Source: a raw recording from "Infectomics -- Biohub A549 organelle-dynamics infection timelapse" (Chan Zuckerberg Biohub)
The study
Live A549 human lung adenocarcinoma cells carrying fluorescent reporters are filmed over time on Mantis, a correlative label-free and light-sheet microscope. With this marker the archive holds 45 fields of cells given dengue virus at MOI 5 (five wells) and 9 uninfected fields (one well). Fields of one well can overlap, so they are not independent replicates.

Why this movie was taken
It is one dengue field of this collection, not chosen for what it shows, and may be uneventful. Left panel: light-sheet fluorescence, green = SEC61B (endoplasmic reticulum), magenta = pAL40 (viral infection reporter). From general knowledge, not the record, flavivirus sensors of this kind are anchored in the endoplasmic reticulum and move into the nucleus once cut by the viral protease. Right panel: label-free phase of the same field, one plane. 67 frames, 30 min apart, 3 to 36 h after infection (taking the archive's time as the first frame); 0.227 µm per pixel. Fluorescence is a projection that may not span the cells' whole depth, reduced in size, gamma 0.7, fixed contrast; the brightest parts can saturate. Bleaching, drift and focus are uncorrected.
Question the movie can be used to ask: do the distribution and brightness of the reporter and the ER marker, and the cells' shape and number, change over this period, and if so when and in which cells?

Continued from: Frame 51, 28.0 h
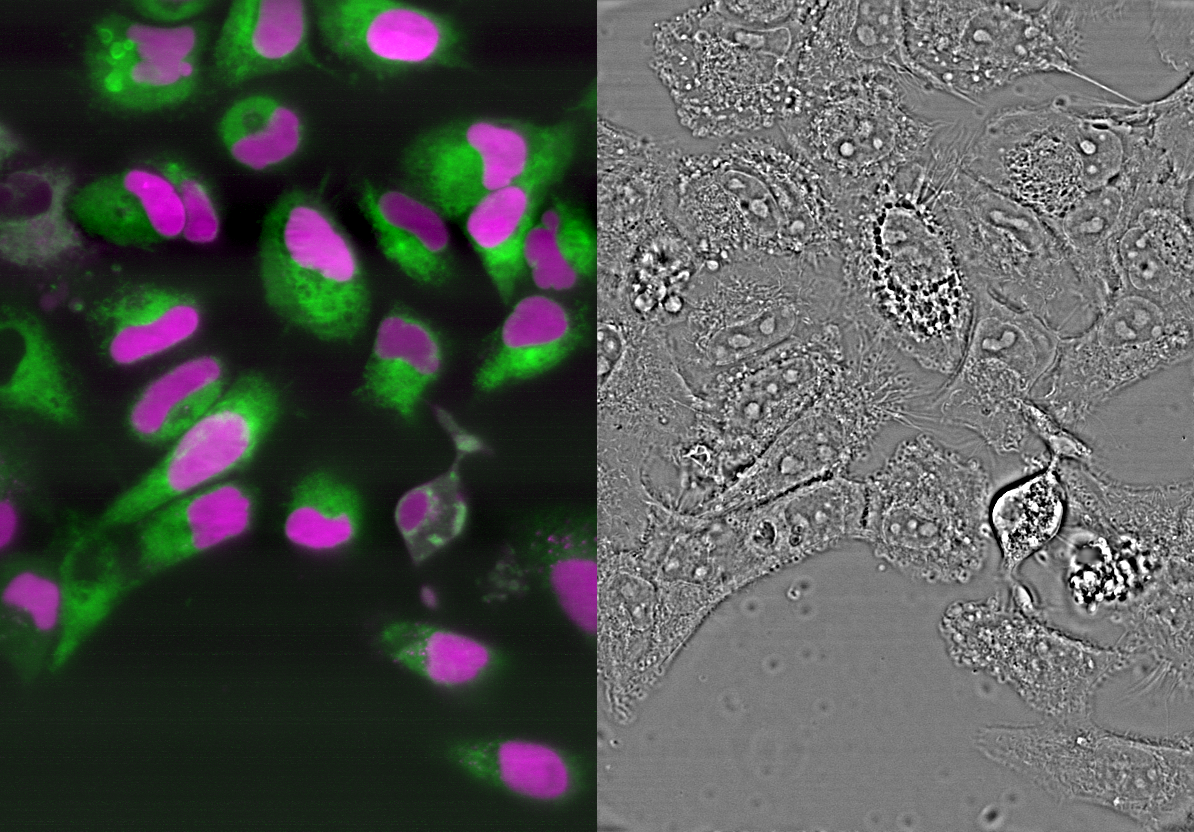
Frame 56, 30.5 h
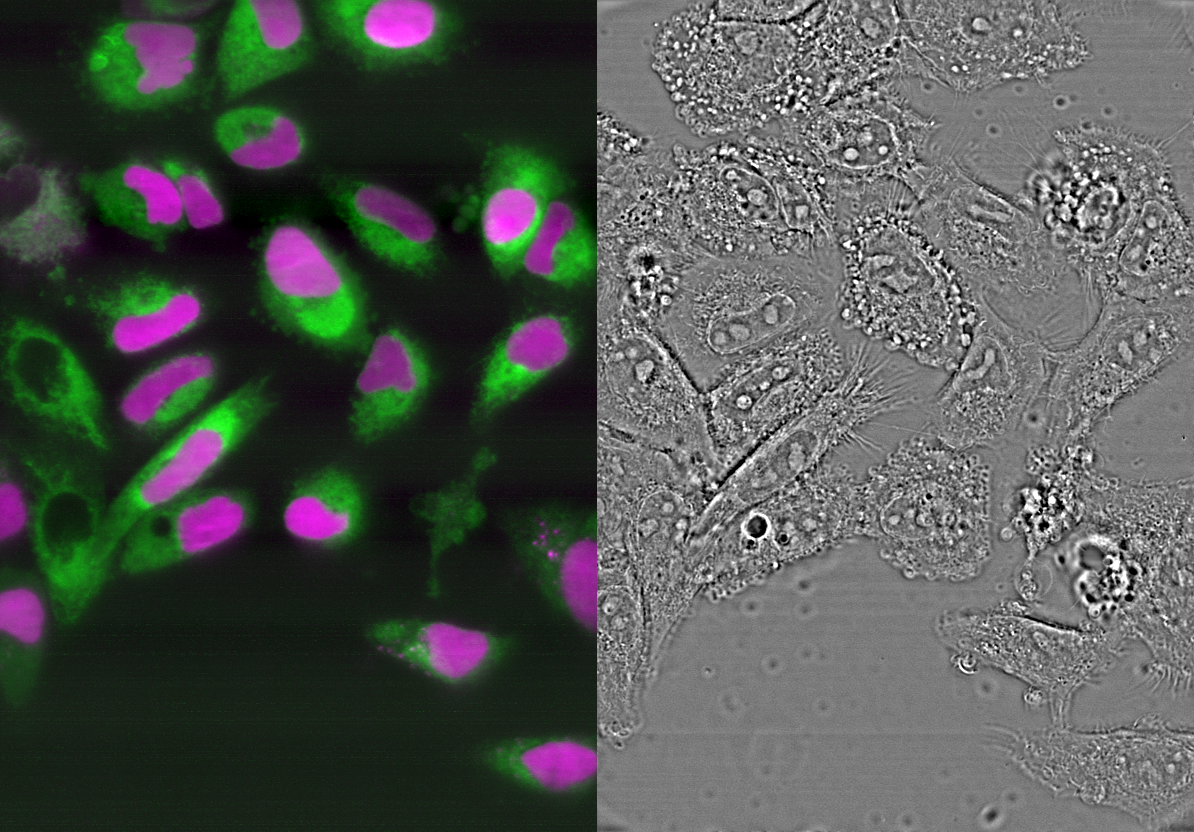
The collapsed spindle-shaped cell finally loses membrane integrity, which confirms its death. It keeps its compact pAL40 body through 29.0 h; at 29.5 h pAL40 is down to a faint balloon beside a broken-up remnant, and by 30.0 h only sparse SEC61B debris remains. Soluble reporter probably escaped on rupture while ER fragments stayed behind.

Another death begins at the upper right. The cell with vesicles beside its nucleus is intact at 30.0 h, but by 30.5 h it is a bleb cluster without a recognisable nucleus. The pAL40-bright neighbour probably survives and spreads into the site; overlying debris could add to its brightness.

Vacuolation does not commit a cell to die: the large central cell loses its dark vesicles by 30.0 h, and its SEC61B gaps give way to a dense mass below an intact nucleus. The top-left cell's SEC61B rings also dwindle.

Two SEC61B-positive cells at the left keep dark nuclei, so they still show no reporter release.

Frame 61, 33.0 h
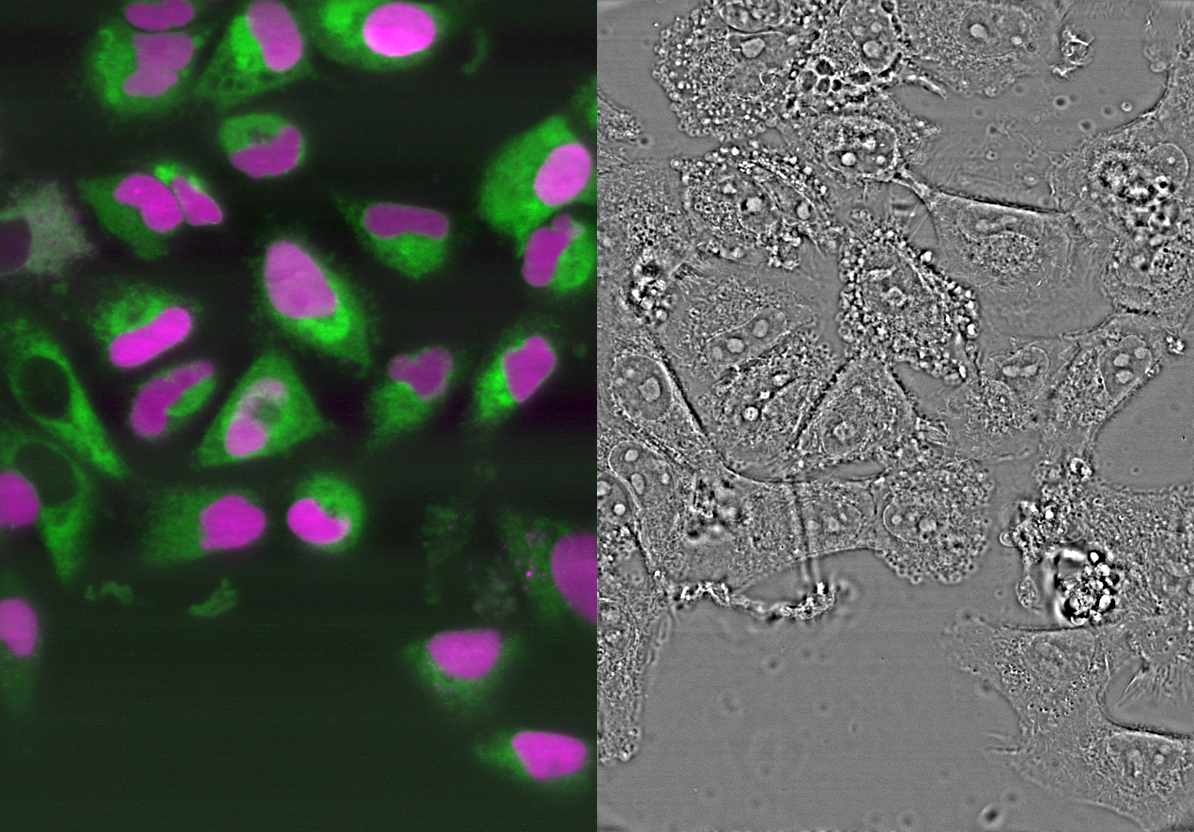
The survivors keep reshaping their nuclei and ER, with no new death or clear onset of reporter release. The most striking change is in the long spindle cell at lower left, which is the central sister that earlier held the dense ER mass. It shortens from 31.5 h and spreads into a triangle by 33.0 h, while its pAL40-rich nucleus separates into two patches by 32.0 to 32.5 h, then forms a horseshoe around an SEC61B-containing centre. It stays flat and pAL40 does not flood the cytoplasm, arguing against mitosis or rupture; deep folding or ER overlying the nucleus is more likely, perhaps as elongating tension relaxes. If so, ER is gathering beside this nucleus a second time.

A cell at the top becomes foamy from about 31.5 h, with holes in its SEC61B matching clustered vacuoles, while its nucleus stays intact. The lower cell's vacuole and matching ER gap are gone by 31.0 h, again showing reversibility.

At the upper right, the pAL40-bright neighbour survives and spreads. Dead-cell debris lies over or inside it; engulfment is possible but unproven. The two left-hand nuclei remain dark.

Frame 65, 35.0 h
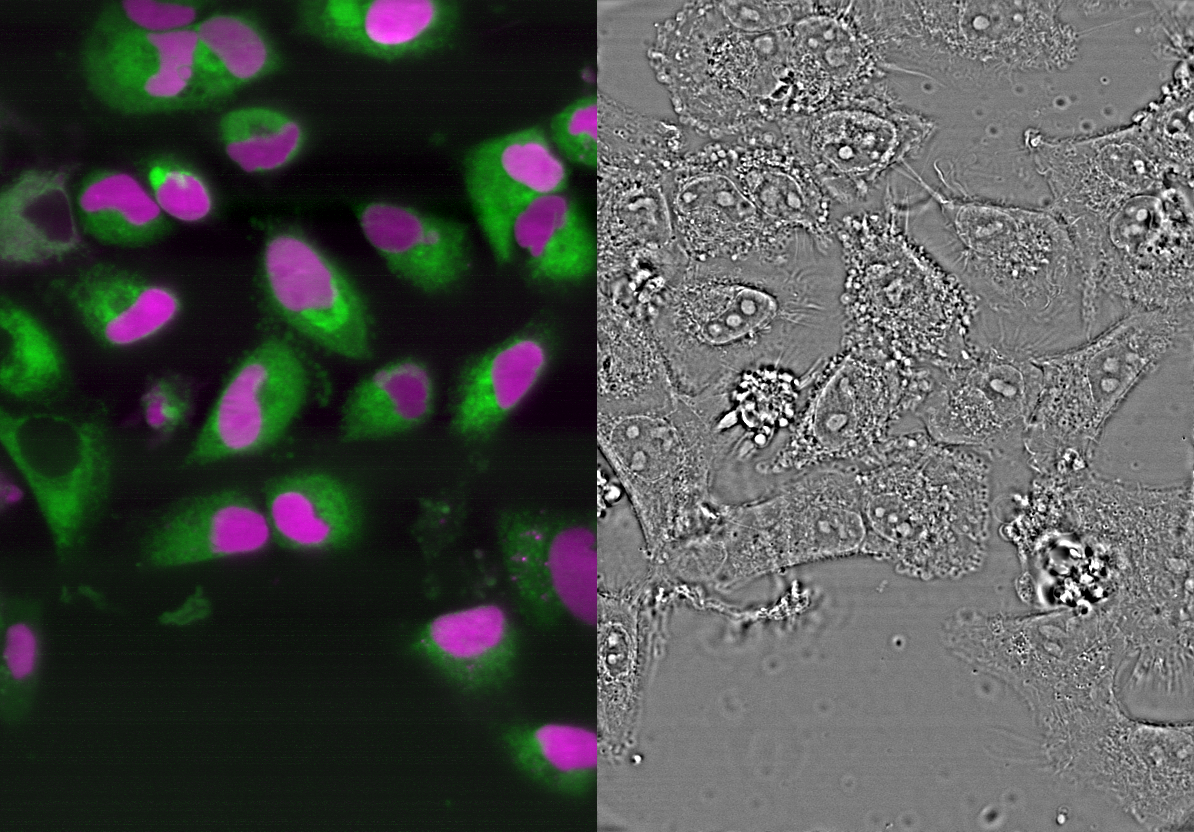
Two more cells collapse abruptly while most of the island survives. At the left edge, a strongly pAL40-positive cell still has an intact nucleus at 34.0 h, but by 34.5 h it has broken into small pAL40-containing bodies. Between 34.5 and 35.0 h, the cell with the crescent-shaped nucleus left of the former spindle cell shrinks into a bleb cluster with retraction fibres, keeping only small pAL40 and SEC61B fragments. Both resemble apoptosis, though the second was dimmer in pAL40 than several survivors, so reporter level alone does not predict death. Its crescent nucleus and dense ER had been stable for at least 1.5 h, giving no obvious warning.

At the top, two reporter-positive cells appear to merge. The foamy cell loses most of its large vacuoles and SEC61B gaps by 34.0 h and is still separated from the SEC61B-rich top-left cell by a sharp border at 34.5 h; by 35.0 h that border is gone, their SEC61B is continuous and their nuclei touch. Cell fusion is the likeliest reading, though one cell sliding over the other is not excluded.

The former spindle cell's horseshoe nucleus becomes one continuous kidney shape by 33.5 h, supporting folding with overlying ER rather than fragmentation. Both SEC61B-positive left-hand cells keep pAL40-poor nuclei; the upper one draws in its long tail by 34.0 h, so motility continues without visible reporter release.

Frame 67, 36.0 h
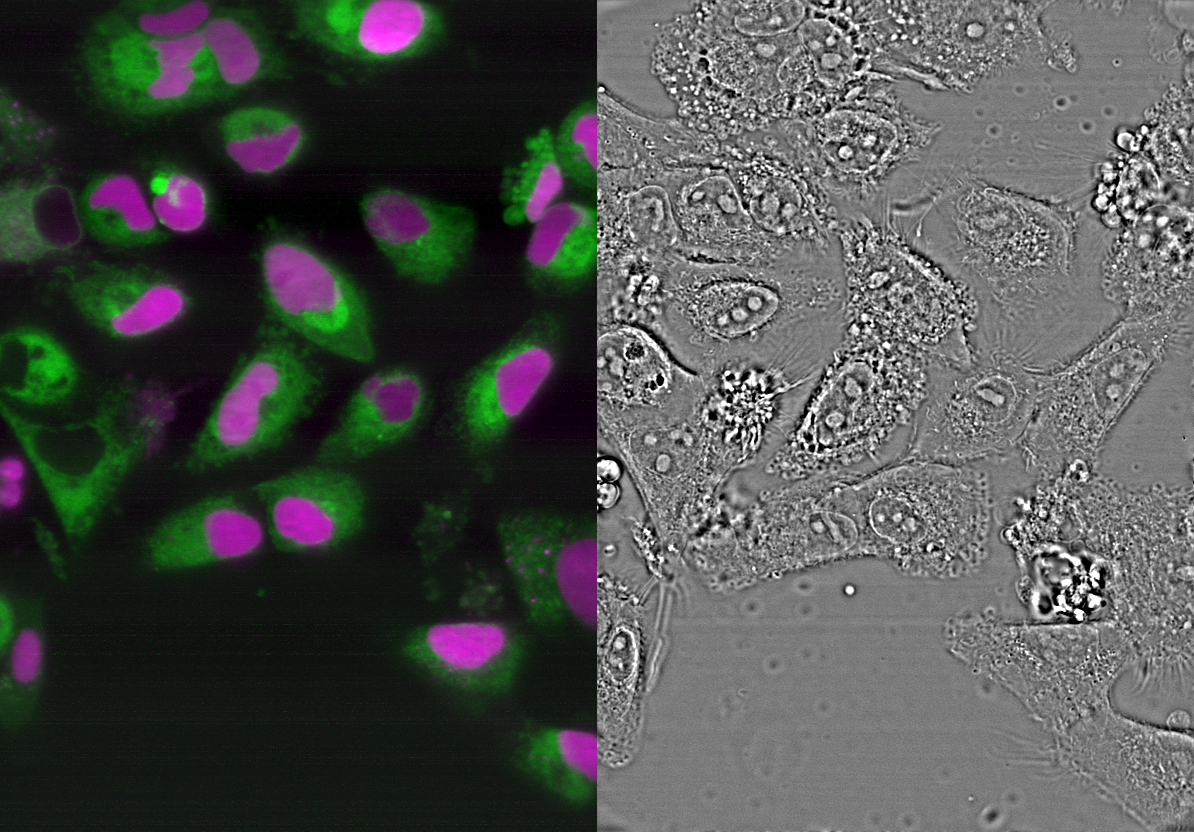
The upper-right cell with the strongly pAL40-positive nucleus collapses in the last half hour, again resembling apoptosis. Still spread at 35.5 h, by 36.0 h it is a cluster of SEC61B-containing blebs around a narrowed pAL40 body, probably its shrunken nucleus. pAL40 has not yet spread into those blebs, so this may be an earlier stage of collapse than in most previous deaths. The crescent-nucleus cell that collapsed earlier loses its compact pAL40 body to a faint haze by 35.5 h, probably as membranes fail, whereas the left-edge remnant still holds pAL40 in rounded bodies.

The merged cells at the top stay continuous, their nuclei pressed together and vacuoles now lining a shared outline, which favours fusion over a passing overlap. The upper of the two SEC61B-rich, pAL40-poor left-hand cells rounds by 36.0 h, with dark vesicles and irregular gaps in its ER: vacuolation, or perhaps early mitosis.

The lower pAL40-poor cell and the upper-left cell with cytoplasmic pAL40 keep dark nuclei to the end, so they show no reporter release. Most survivors retain nuclear pAL40. Uninfected fields of this experiment show neither filled nuclei nor such blebbing collapses, so both are probably consequences of infection, although nothing here shows virus in any one cell.

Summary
Dengue's polyprotein is made on ER membrane, which SEC61B marks. If pAL40 is an ER-anchored sensor, viral protease should free it to enter the nucleus. At 3 h most nuclei were comparatively dark and pAL40 lay in cytoplasm and puncta. From about 7 to 12.5 h it accumulated in many nuclei; in one upper-right cell the cytoplasmic signal halved as the nucleus filled (11.0–12.5 h). A slender upper cell followed at 15.0–16.5 h, without dividing. By 19.5 h most nuclei were bright. A similar sensor in other dengue-infected cells began to translocate near 8 h (PMC9640912).

Reporter-positive cells kept dividing to about 25 h: pAL40 dispersed when the nuclear envelope broke down, then daughters re-imported it within about 30 min. Many cells gathered SEC61B beside indented nuclei; the most persistent mass, in a central sister, lasted from about 11 to 23 h and then dispersed.

Eight cells collapsed in ways resembling apoptosis: one by 18.0 h, one by 21.0 h, two by 25.0 h, one by 30.5 h and three from 34.5 to 36.0 h. Packaged reporter later faded, probably as membranes failed. Two top cells probably fused at 34.5–35.0 h.

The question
Yes for the reporter, largely for the rest. pAL40 is mostly cytoplasmic at 3 h, nuclear in many cells by 12.5 h and in most from 19.5 to 36 h; a few left-hand cells keep dark nuclei. In three uninfected fields, all from one well, typical nuclei stay near 0.3–0.5 of their cytoplasm throughout and almost none fill, whereas fields from two other dengue wells fill on the same schedule. Infection is therefore the likely cause. SEC61B becomes more one-sided around nuclei from 10.5–14.5 h, with gaps or rings around 28 h; this asymmetry is also stronger in the dengue fields, but brightness is confounded by thickness and uncorrected imaging. Visible cells rise from roughly 16 at 3 h to the high twenties by 19.5 h, then about 25 at 36 h, although cells also cross the field edge. No lasting bleb clusters appeared in the uninfected fields, which instead approached confluence, so the deaths are probably infection-related. Still, all eight dying cells had nuclear reporter and so had most survivors, so the reporter does not predict which cells die.

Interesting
1. pAL40 puncta decline in this field, but also in uninfected fields, so their loss is not a sign of release; bleaching or turnover in degradative compartments is likelier. The binucleate cell filled both nuclei from about 10.5 h while its bright puncta stayed outside them, so the puncta may be a pool the protease cannot reach. Lysosome staining and a cleavage-dead reporter would test it.

2. The upper-left cell retains cytoplasmic pAL40 around a dark nucleus at 36 h, like an uninfected cell, beside bright neighbours, so it may have escaped infection or restricted replication. The reporter-poor left-edge cells are less informative, because they may simply lack reporter. Moderate confidence; endpoint NS3 or double-stranded RNA staining would tell.

3. Dense SEC61B masses fit into nuclear dents, and several relaxed (24.0, 27.0 h). Dengue concentrates ER in perinuclear replication compartments in other cells (PMC10754076), and the stronger asymmetry in dengue fields supports that; a crowded centrosome–Golgi region remains possible. Golgi and NS3 labels plus nocodazole would separate them, since the closely related Zika compartments moved without microtubules.

